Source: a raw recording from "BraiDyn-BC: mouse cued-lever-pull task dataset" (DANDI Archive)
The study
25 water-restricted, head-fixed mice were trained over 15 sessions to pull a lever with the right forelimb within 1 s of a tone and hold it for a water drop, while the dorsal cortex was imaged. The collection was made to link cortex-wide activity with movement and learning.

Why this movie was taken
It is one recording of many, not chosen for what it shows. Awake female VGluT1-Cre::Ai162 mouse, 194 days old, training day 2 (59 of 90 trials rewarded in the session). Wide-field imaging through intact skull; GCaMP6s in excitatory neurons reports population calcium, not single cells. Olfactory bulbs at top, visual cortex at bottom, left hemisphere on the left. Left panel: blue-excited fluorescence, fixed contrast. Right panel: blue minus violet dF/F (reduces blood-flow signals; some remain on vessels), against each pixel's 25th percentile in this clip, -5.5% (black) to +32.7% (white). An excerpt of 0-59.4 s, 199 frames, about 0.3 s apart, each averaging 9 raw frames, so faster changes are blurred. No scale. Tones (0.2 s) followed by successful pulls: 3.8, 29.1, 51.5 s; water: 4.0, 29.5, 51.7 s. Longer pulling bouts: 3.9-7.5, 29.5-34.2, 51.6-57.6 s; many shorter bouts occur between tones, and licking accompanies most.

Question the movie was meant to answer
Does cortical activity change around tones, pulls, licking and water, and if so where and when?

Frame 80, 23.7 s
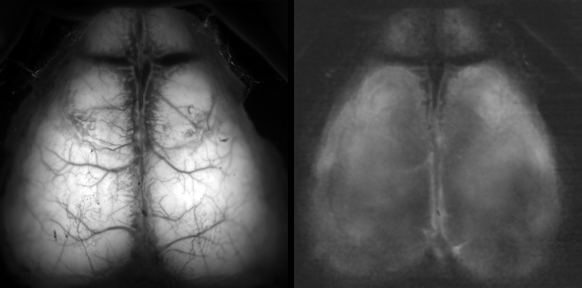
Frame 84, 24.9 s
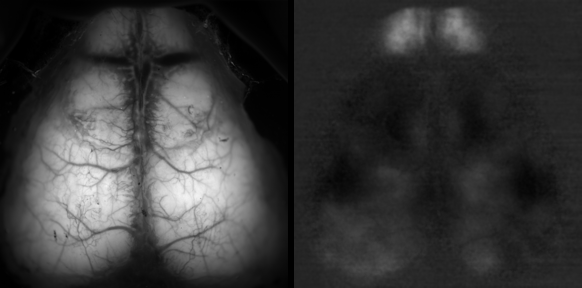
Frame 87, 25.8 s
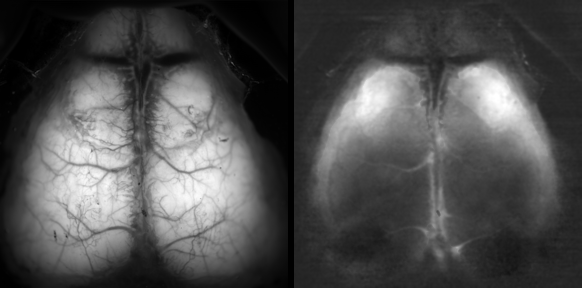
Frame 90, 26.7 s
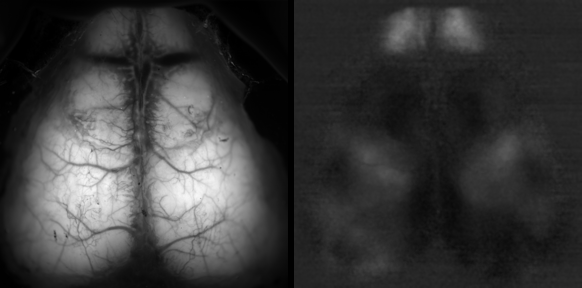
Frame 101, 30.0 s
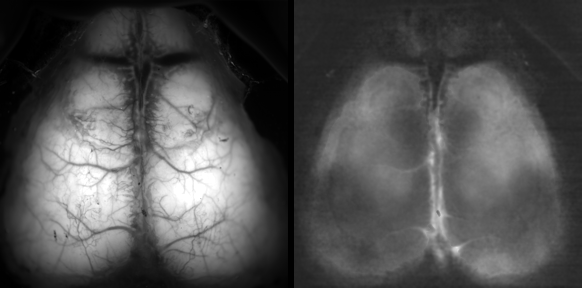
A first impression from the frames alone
A midline state appears within about a second before several pulls, as if it marks readiness. Seen: paired medial frontal and/or retrosplenial activity around low limb or parietal cortex at 16.8-17.4, 22.5, 28.8, 36.3-37.2 and 44.1-44.4 s. Recorded pulls follow at 18.1, 23.2, 29.4, 37.5 and 44.7 s, so the state is seen within about 0.3-0.7 s of every one of these pulls. The 44.1 s rise takes one 0.3 s step and runs into the 44.7 s burst. The weaker frontal patches at 3.3 s, without clear retrosplenial activity, also precede a pull at 3.9 s. The notes treat this mainly as a quiet state. Inference: its late phase may be preparation or the decision to act, not idling, because it also precedes uncued pulls. Against this: pulls are frequent, so any quiet gap ends in one, and the 25.8 and 47.7 s bursts lacked a clear midline lead.

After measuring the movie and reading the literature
Midline brain pattern in pauses before pulls
When this mouse pauses, activity along the middle of its cortex briefly stands out against quiet limb areas, and 8 of 9 such episodes ended within a second of a lever pull, but the pattern is commoner in stillness and in another mouse came without pulls, so it is not shown to mark a decision to act.

Limits first. A readiness claim needs whole sessions, paw and face video and the violet channel; none could be used here. The strictest test available, a shuffle of whole gaps, did not establish the index in this clip (p=0.12-0.14) and gave 0.05-0.12 in two further sessions of the same mouse.

What is seen: in pauses between lever bouts, medial frontal and retrosplenial patches brighten while limb and parietal cortex stay low, for example 6.6% and 7.1% against -1.5% at 28.8 s. By a fixed rule, 8 of 9 epochs end, and 7 of 9 start, within a second of a pull; 8 of 12 pulls after a gap were led by one. The bursts at 25.8 and 47.7 s had no earlier lead.

Processing is unlikely to have made the map: it is in the blue-only panel (r=0.97), motion is at most 0.05 px, and the sinus is dimmer than its flanks in this clip. Averaging to 0.3 s could smear pull onset into the last frame; dropping that last 0.3 s did not remove the excess, though with load at most 0.4 it nearly vanished here (1.00 vs 0.92). The clip was cut to one minute, so counts are small.

Meaning: the midline-minus-limb index falls with movement in 6 of 6 movies, but mainly because limb cortex is active in movement; midline signal alone does not rise in stillness. Stillness therefore favours the state without being sufficient. In #51, a similar map came in still periods with no pull for 2-5 s, and only 1 of 10 epochs ended within a second of a pull; in #54 day 2, which was not still, 0 of 6.

In the filmed mouse the link exceeds time-matched quiet in 3 of 3 sessions (0.95 vs 0.69, 0.75 vs 0.59, 0.65 vs 0.34), and 8 of 10 template-defined epochs in its two other sessions ended within a second of a pull. But only 3 of 11 day-4 pulls were led by the state, and no excess is established in the other two mice. Covert movement is open: the dataset paper says paws and nose move first.

The nearest opened paper, PMC9671502, already ties stillness and cortex-wide change to coming lever pulls; what is left is the brief midline map, in one mouse. I judge the pattern real, pause-related, and readiness untested as a cause.

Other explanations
1. Preparation or decision to pull (about 15%). FOR: the same-mouse excess above, in 3 of 3 sessions of ONE mouse; it survives dropping the last 0.3 s before pulls (load at most 0.7: 1.00/0.74, 0.83/0.59, 0.70/0.37; load at most 0.4 in main: 1.00/0.92, almost no excess). Circular shift p<0.01, 0.054, 0.016. Template: 8 of 10 held-out epochs ended within 1 s of a pull. Risk-set test +2.8, n=23, p=0.004, optimistic because controls are reused. AGAINST: the stricter gap shuffle gives index p=0.12-0.14 in main (midline p=0.02-0.03) and 0.05-0.12 for days 4+11 (midline 0.15-0.41); day 4 alone shows nothing (index p=0.44-0.75). Only 3 of 11 day-4 pulls were led by the state, and 3 of 14, 1 of 4 and 0 of 2 in other mice, no more than control windows. The three movies of other mice pooled p=0.73; in #51 before 3 pulls midline and limb rose together.

2. Early unrecorded movement (paw, nose, whisker, posture; about 20%). FOR: the paper says forepaws and nose move before lever onset; 2 s load bins cannot exclude it. AGAINST: limb signal mostly stays low; load bins are 0.1-0.2 for 17.1, 28.2 and 36.0 s but 0.6 for 22.5 and 44.1 s.

3. Sinus or blood-flow artefact (under 5%): distinct frontal and retrosplenial patches, flanks brighter than sinus in the main clip; violet and masked-vein tests not possible.

4. Display or baseline effect (under 5%): falling limb signal inflates the difference, but midline itself reaches 5-10%.

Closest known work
PMC9671502 (opened, passages; nearest): self-initiated lever pulls with wide-field calcium imaging; pulls decodable 3-5 s ahead, body movement decreases before pulls, limb cortex most informative, retrosplenial and motor cortex also change. Same: stillness and cortex-wide change before pulls. Differs: uncued, slower, no midline-over-limb state in passages read. Left as new: only the brief midline map and its sub-second timing, in one mouse.

PMC10592480 (opened, passages): strong fluctuating activity in quiet rest that changes before locomotion onset. Differs: locomotion, anterior lateral frontal variance.

PMC10120783 (opened, passages): M2 activity and connectivity changes before spontaneous locomotion. Differs: behaviour and measure.

PMC12871110 (opened, passages): wide-field motifs including parietal-retrosplenial, and cortex-behaviour correlation in the second before forepaw movement. Differs: genotype question, no lever.

PMC13738511 and PMC13746218 (opened, abstract only): in mice the phase of a rest-derived mode at a randomly timed cue predicts the lever pull. Close in idea; its dataset and maps could not be read.

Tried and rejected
Could not be run: whole sessions and 15-day learning trend, violet channel, masked veins, paw/face video, continuous load. Motion and sinus as cause of the main-clip pattern: not supported. Thresholds: same-mouse excess at most settings, not day 4 at the loosest (0.50 vs 0.66); none in #54 day 12; in #51 only at high thresholds, from few frames (7-15), inferred to be the single 40.5-42.0 s epoch. Hit vs missed tones: too few, confounded by mouse. Licks counted as actions: main and day 11 similar, day 4 lost the excess (0.50 vs 0.62). Corrected from my first version: I called both seldom-pulling mice still; #54 day 2 was not (epoch loads 0.5-1.6).

